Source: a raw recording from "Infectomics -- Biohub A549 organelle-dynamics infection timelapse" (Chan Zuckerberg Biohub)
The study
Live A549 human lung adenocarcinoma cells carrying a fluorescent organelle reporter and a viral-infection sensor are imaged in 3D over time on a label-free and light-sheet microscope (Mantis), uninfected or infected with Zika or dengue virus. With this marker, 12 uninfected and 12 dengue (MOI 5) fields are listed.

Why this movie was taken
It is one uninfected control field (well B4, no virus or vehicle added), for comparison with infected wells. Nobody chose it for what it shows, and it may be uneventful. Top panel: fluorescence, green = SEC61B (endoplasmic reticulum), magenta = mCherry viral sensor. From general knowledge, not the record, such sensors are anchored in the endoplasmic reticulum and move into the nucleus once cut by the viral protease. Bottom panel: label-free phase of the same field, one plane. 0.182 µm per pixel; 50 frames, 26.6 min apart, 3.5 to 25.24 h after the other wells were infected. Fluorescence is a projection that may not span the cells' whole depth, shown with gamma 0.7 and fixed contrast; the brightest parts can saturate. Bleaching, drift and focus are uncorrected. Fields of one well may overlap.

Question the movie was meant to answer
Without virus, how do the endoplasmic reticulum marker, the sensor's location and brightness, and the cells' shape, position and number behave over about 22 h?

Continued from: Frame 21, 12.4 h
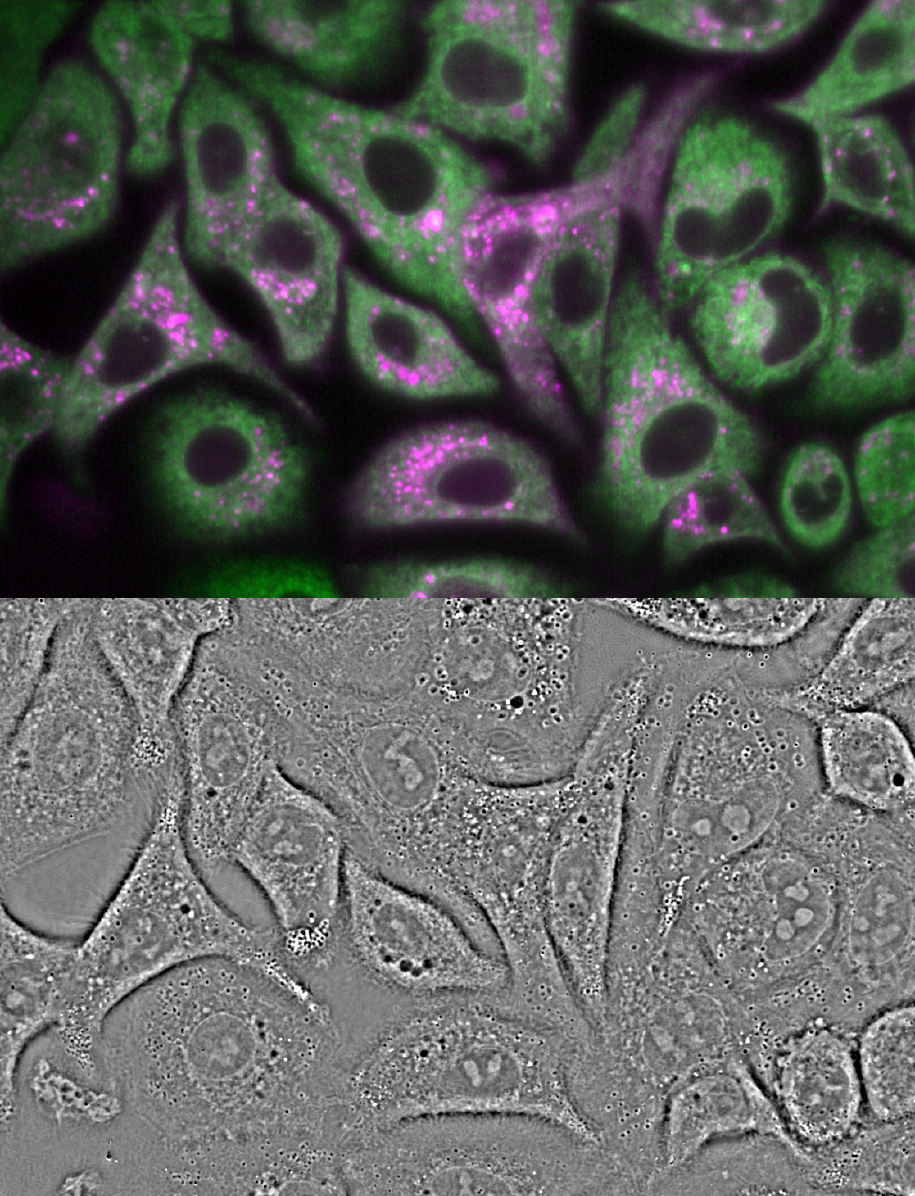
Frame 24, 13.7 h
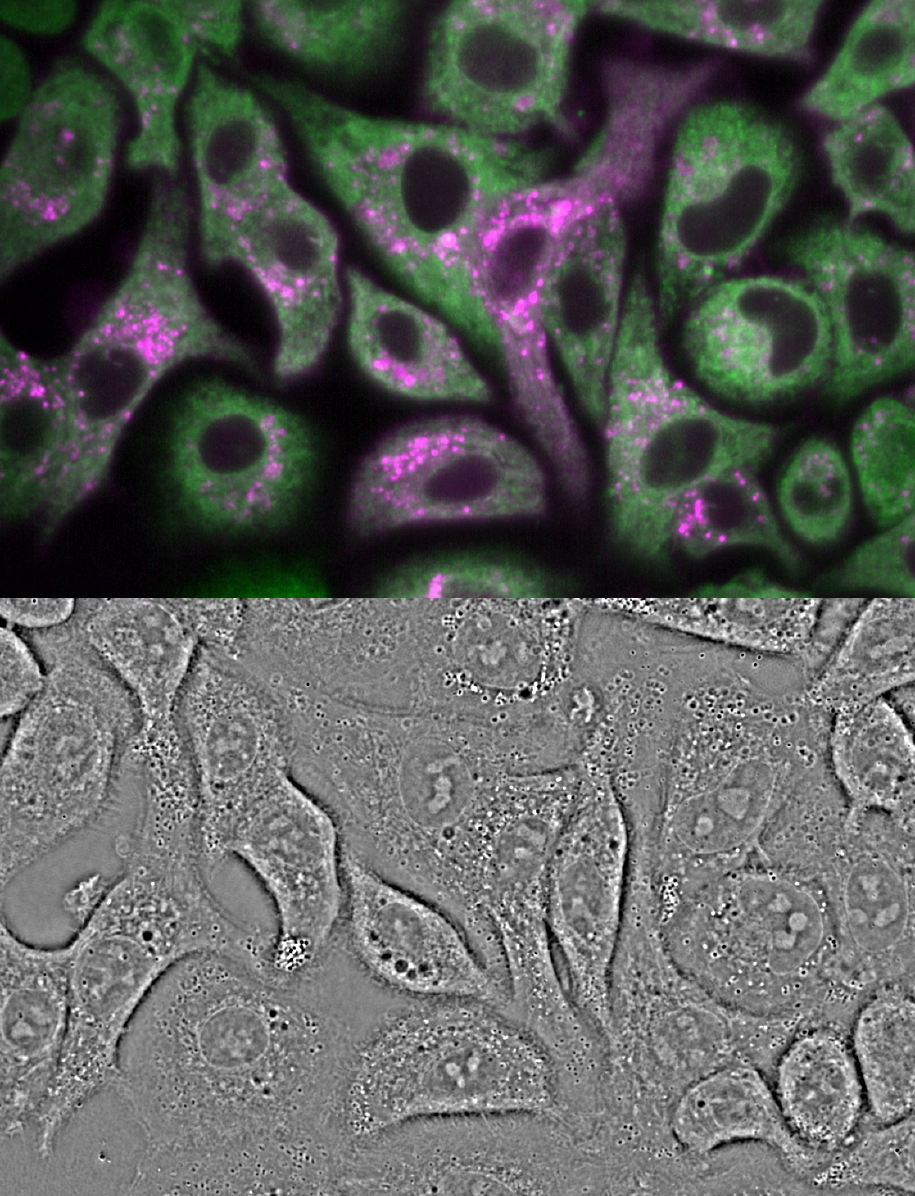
The uninfected left-edge A549 cell changes its pulling direction twice, so its body swings rather than travels. By 12.8 h its sideways process thins while a lower arm extends, with the nucleus moving the same way. It is spindle-shaped at 13.3 h, but by 13.7 h its upper end broadens against a neighbour, a side process returns, the lower arm tapers and the nucleus moves back. Opposing protrusions are probably competing for traction. Its puncta stay between nucleus and upper end throughout. A short ER line appears across its nucleus, probably a nuclear-envelope fold.

The sensor-rich cell stretches further: its front fans into the upper gap and its tail lengthens, while the nucleus still barely moves. Its slender neighbour withdraws its upper arm. The half-moon cell below the crescent-bearing cell pulls in its right corner by 13.7 h, whereas the crescent-bearing cell keeps its pointed end.

The upper kidney-shaped nucleus opens into a bean, suggesting reversible deformation. The oval cell stays undivided, and no nucleus shows convincing sensor entry.

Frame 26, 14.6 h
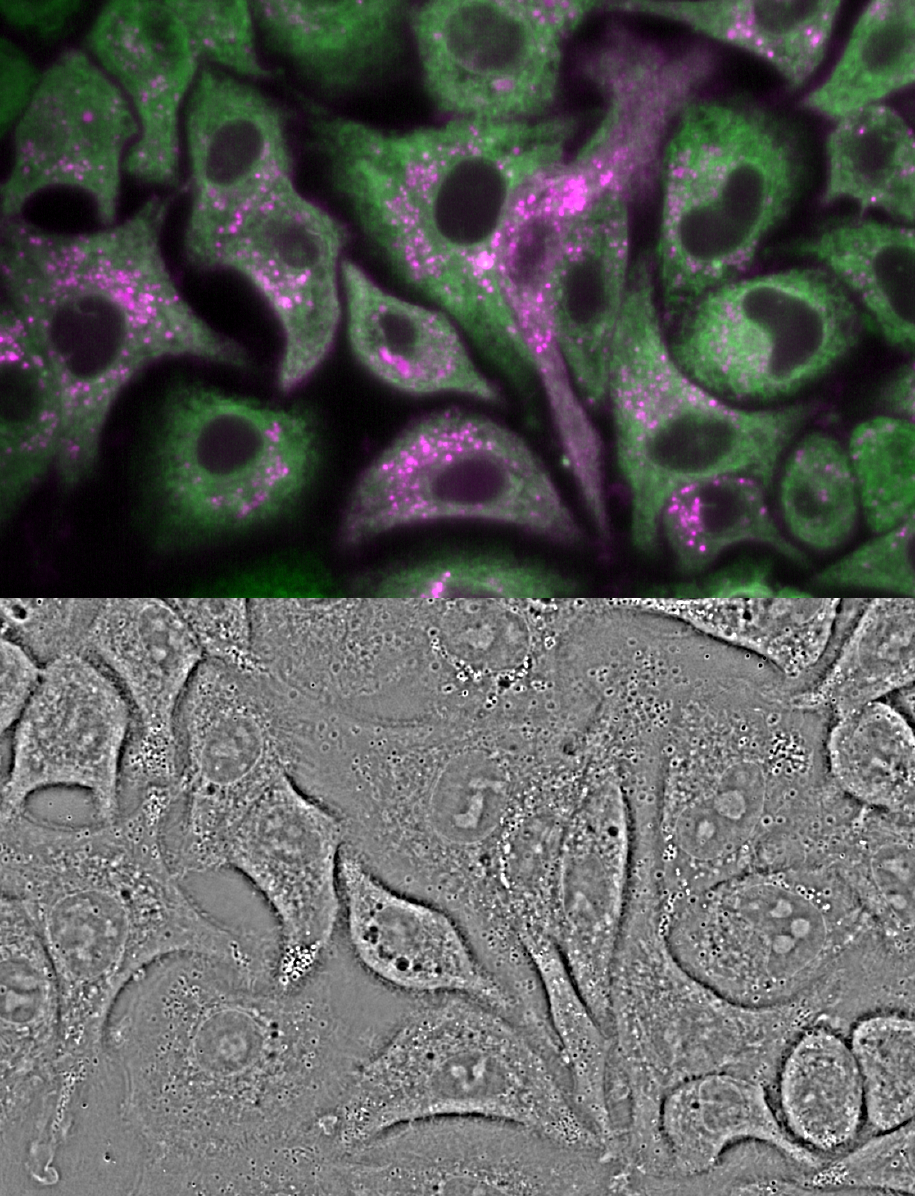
The uninfected left-edge A549 cell ends its tug-of-war by spreading. Its spindle broadens by 14.1 h, its nucleus moves up and becomes rounder, and the clustered sensor puncta disperse around it. Flattening has probably opened room for vesicles to spread along microtubules. The short ER line still crosses the nucleus, supporting an envelope fold. Below, phase shows a thin, ruffle-tipped process with little SEC61B.

Its upper-left neighbour advances too, so the two cells narrow the gap between them by 14.1 h and reduce it to a small oval by 14.6 h. The neighbour's two feet flank a smooth, concave edge, probably a contractile actin arc strung between adhesions.

The half-moon cell below the crescent-bearing cell pushes out both corners, and its free edge bows inward in the same way. The sensor-rich cell's tail tapers to a point while its puncta gather ahead of a still-stalled nucleus. The upper kidney-shaped nucleus stays an open bean: it hazes at 14.1 h, but at 14.6 h its notch is no deeper than at 13.7 h in any clear way. No cell divides or dies, and no nucleus shows convincing sensor entry.

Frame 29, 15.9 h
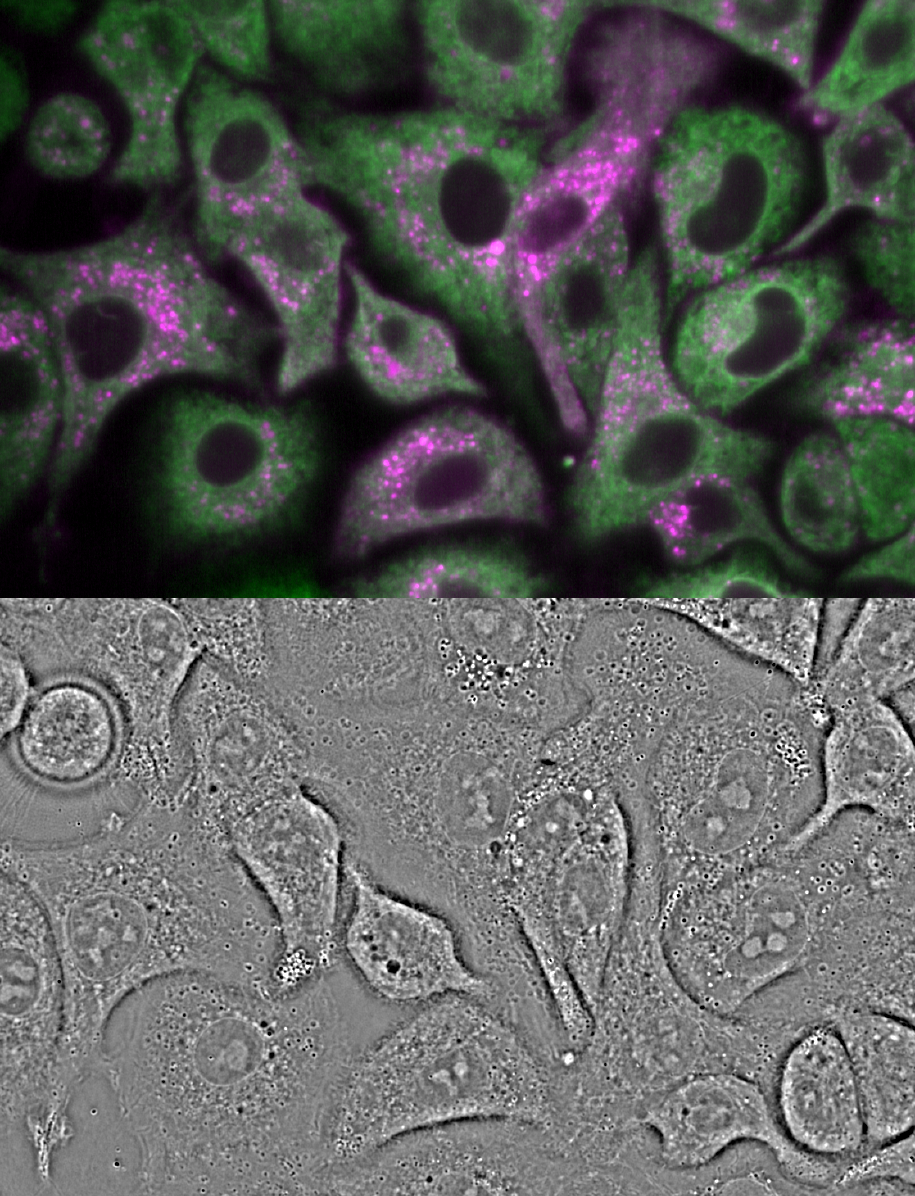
The uninfected A549 cell that was closing the gap above the left-edge cell probably enters mitosis, the first strong candidate in this film. It is still attached on its two feet at 15.5 h, but by 15.9 h it is a smooth, phase-bright sphere with fine radial strands, probably retraction fibres, left on the vacated substrate. SEC61B and sensor puncta fill a compact disc with no evident nucleus. Cortical actomyosin tension, swelling and adhesion loss would round it; without a chromosome marker or a division, detachment or early death remains possible, though it shows no blebs.

The sensor-rich cell breaks its long stall. Its tail thins until 15.5 h, then shortens abruptly to a blunt end as the nucleus shifts forward, suggesting that rear adhesions were restraining it. The half-moon cell likewise loses its right corner after 15.5 h, while the rounded cell at upper right spreads and grows a tapered process.

No nucleus shows convincing sensor entry.

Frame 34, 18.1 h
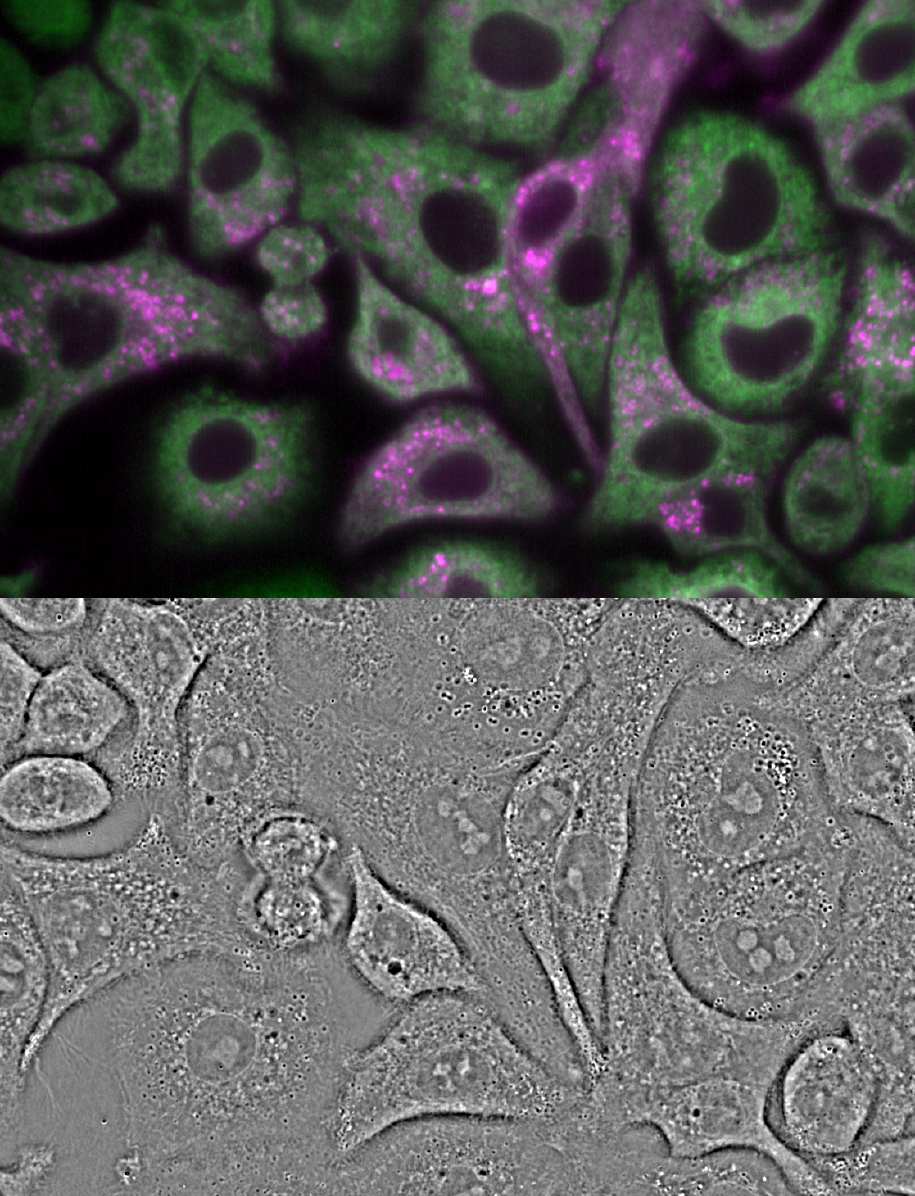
Two uninfected A549 cells divide, confirming that the rounding at 15.9 h was mitosis. By 16.4 h two daughters replace that sphere; by 18.1 h one has spread into a polygon, while the other stays a phase-bright oval, so re-adhesion is unequal. A second cell, beside the arched cell, is still attached at 17.3 h, a sphere at 17.7 h and pinched in two at 18.1 h. An actomyosin ring is probably closing its waist, while lobed margins suggest cortical blebbing. SEC61B-labelled ER and sensor puncta reach both daughters in each division, so puncta do not prevent mitosis, and the temporary lack of a clear nucleus is not cleavage.

The lower kidney-shaped nucleus swings its indentation from sideways to upward, largely by 17.3 h, with dense ER following, again fitting nucleus–centrosome rotation. Its cell closes the gap to the upper one.

The sensor-rich cell regrows a thin tail carrying puncta, and its nucleus stalls again. No interphase nucleus shows convincing sensor entry.

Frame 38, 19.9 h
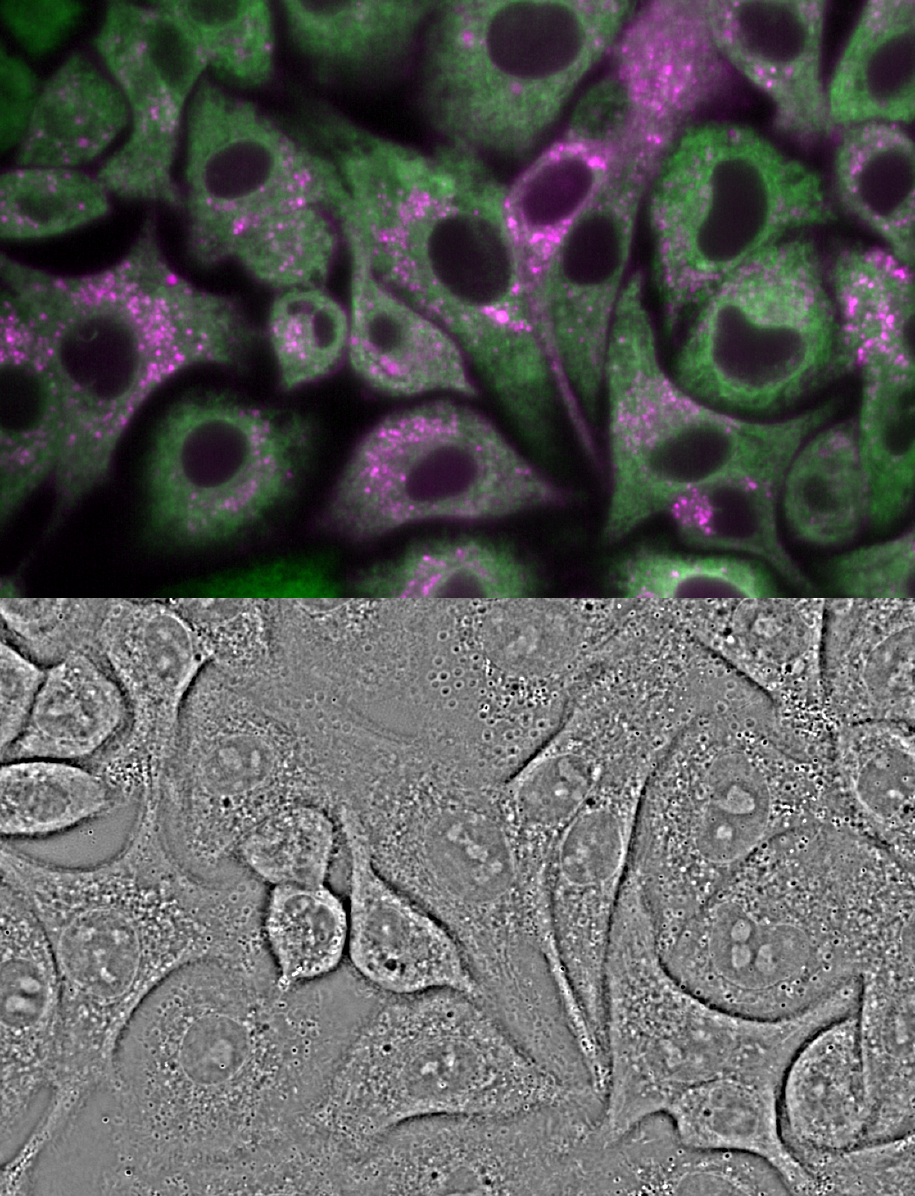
The second dividing A549 cell finishes its furrow, and its uninfected daughters enter interphase at different rates. By 18.6 h the waist has closed and both daughters are smooth and rounded, with ER-poor bars or lobes that are probably chromatin being re-enclosed by nuclear envelope. In the lower daughter these gaps enlarge into a lobed nucleus around clustered sensor puncta, probably at the centrosome; it stays compact with a pointed foot. The upper daughter flattens from 19.0 h and presses against or over its neighbour, so their SEC61B signals become hard to separate and its nucleus is not resolved. Unequal respreading thus recurs, perhaps because adhesion space differs. The lower daughter's emerging nucleus stays sensor-poor, consistent with the sensor still being held outside it.

The left-edge cell shortens its arm toward the daughters. At lower right, a neighbour extends a process around the oval cell, still undivided. The sensor-rich cell's tail thins again, its nucleus nearly stationary; that nucleus hazes at 19.0 h but clears again, so this is not cleavage.

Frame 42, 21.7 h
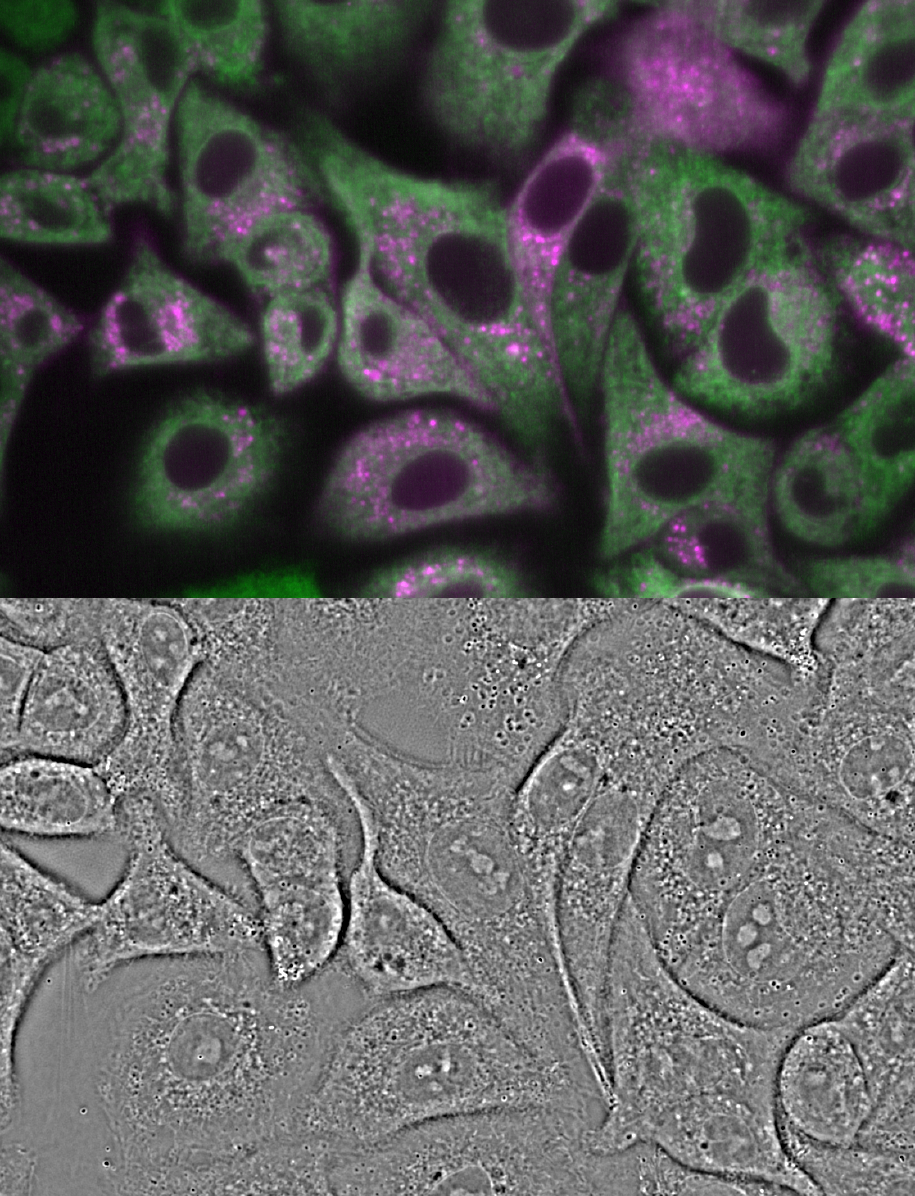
The left-edge A549 cell divides, the third division in this uninfected field. It is still spread at 20.4 h, a sphere with radial retraction fibres at 20.8 h, and two rounded daughters at 21.2 h. By 21.7 h the right daughter is a triangle whose sensor puncta flank a re-formed, sensor-poor nucleus. Its probable sister at the edge also respreads, and the two meet at a narrow point that could hold the midbody. Both flatten faster than the previous pair, supporting the idea that open substrate speeds re-adhesion. In that previous pair, the upper daughter's ER now outlines a lobed nucleus around central puncta.

The two kidney-shaped nuclei move closer, and the lower indentation swings from upward toward the right. A single phase outline now surrounds both and the border between the cells fades; overlap is likelier than fusion, but neither is established.

The sensor-rich cell's front fans wider into the upper gap while its tail thins and its nucleus stays put. No nucleus shows convincing sensor entry.

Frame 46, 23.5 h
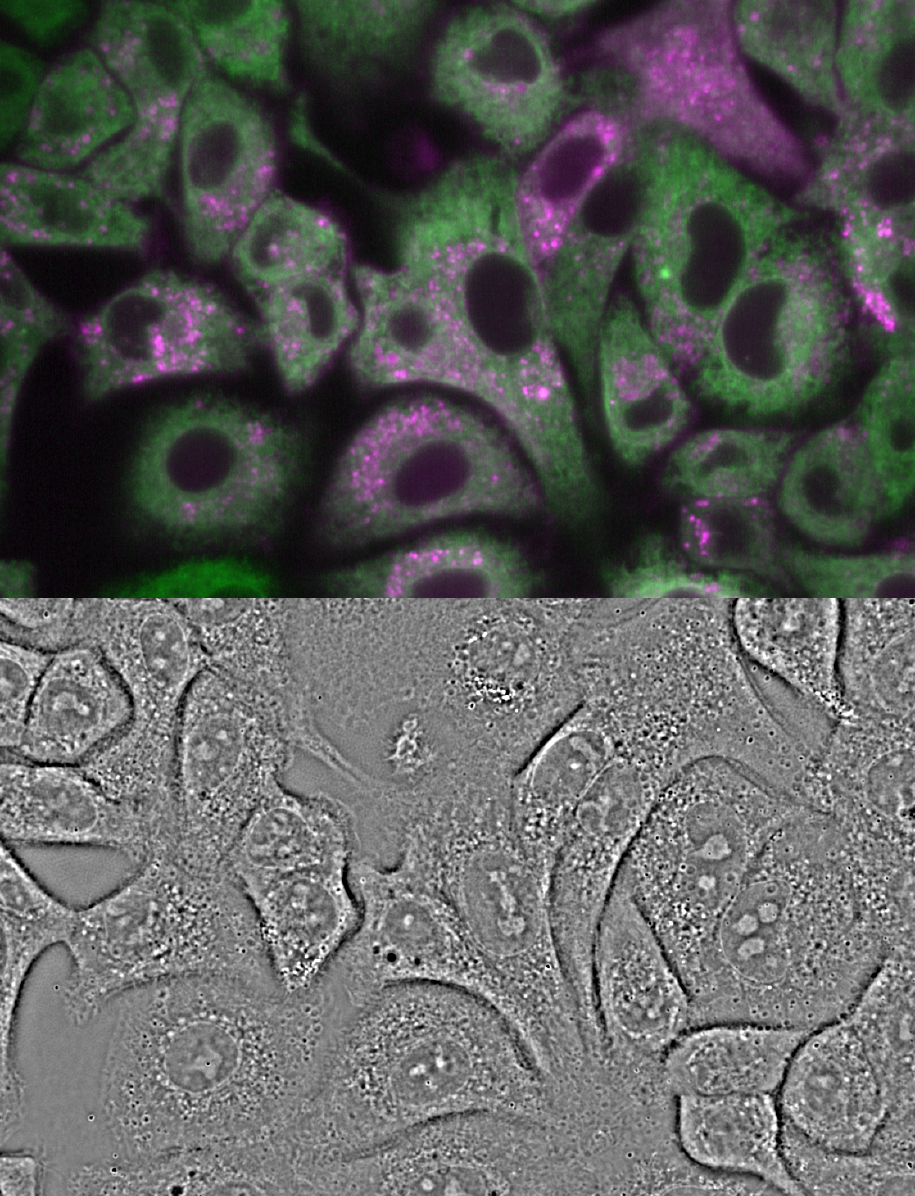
The uninfected A549 population keeps cycling: a fourth cell divides, and a fifth probably does. Below the kidney-shaped nuclei, a spread cell's nucleus loses definition by 22.1 h. It is a sphere with a dense SEC61B patch at 22.6 h and two daughters at 23.0 h, so ER is probably displaced around spindle and chromatin. By 23.5 h one daughter is a spindle whose sensor puncta cluster beside a sensor-poor nucleus, while the other wedges among neighbours. The cell at the top border rounds on radial retraction fibres at 22.1 h; a smaller cell then respreads there, its probable sister mostly out of view.

The sensor-rich cell finally releases its tail between 22.1 and 22.6 h, and puncta gather behind a nucleus that advances only slightly. The large central cell withdraws its process from the upper gap after 23.0 h, leaving SEC61B-bearing strands.

A border between the kidney-nucleus cells is visible again, favouring overlap over fusion. Nuclei show no convincing sensor entry.

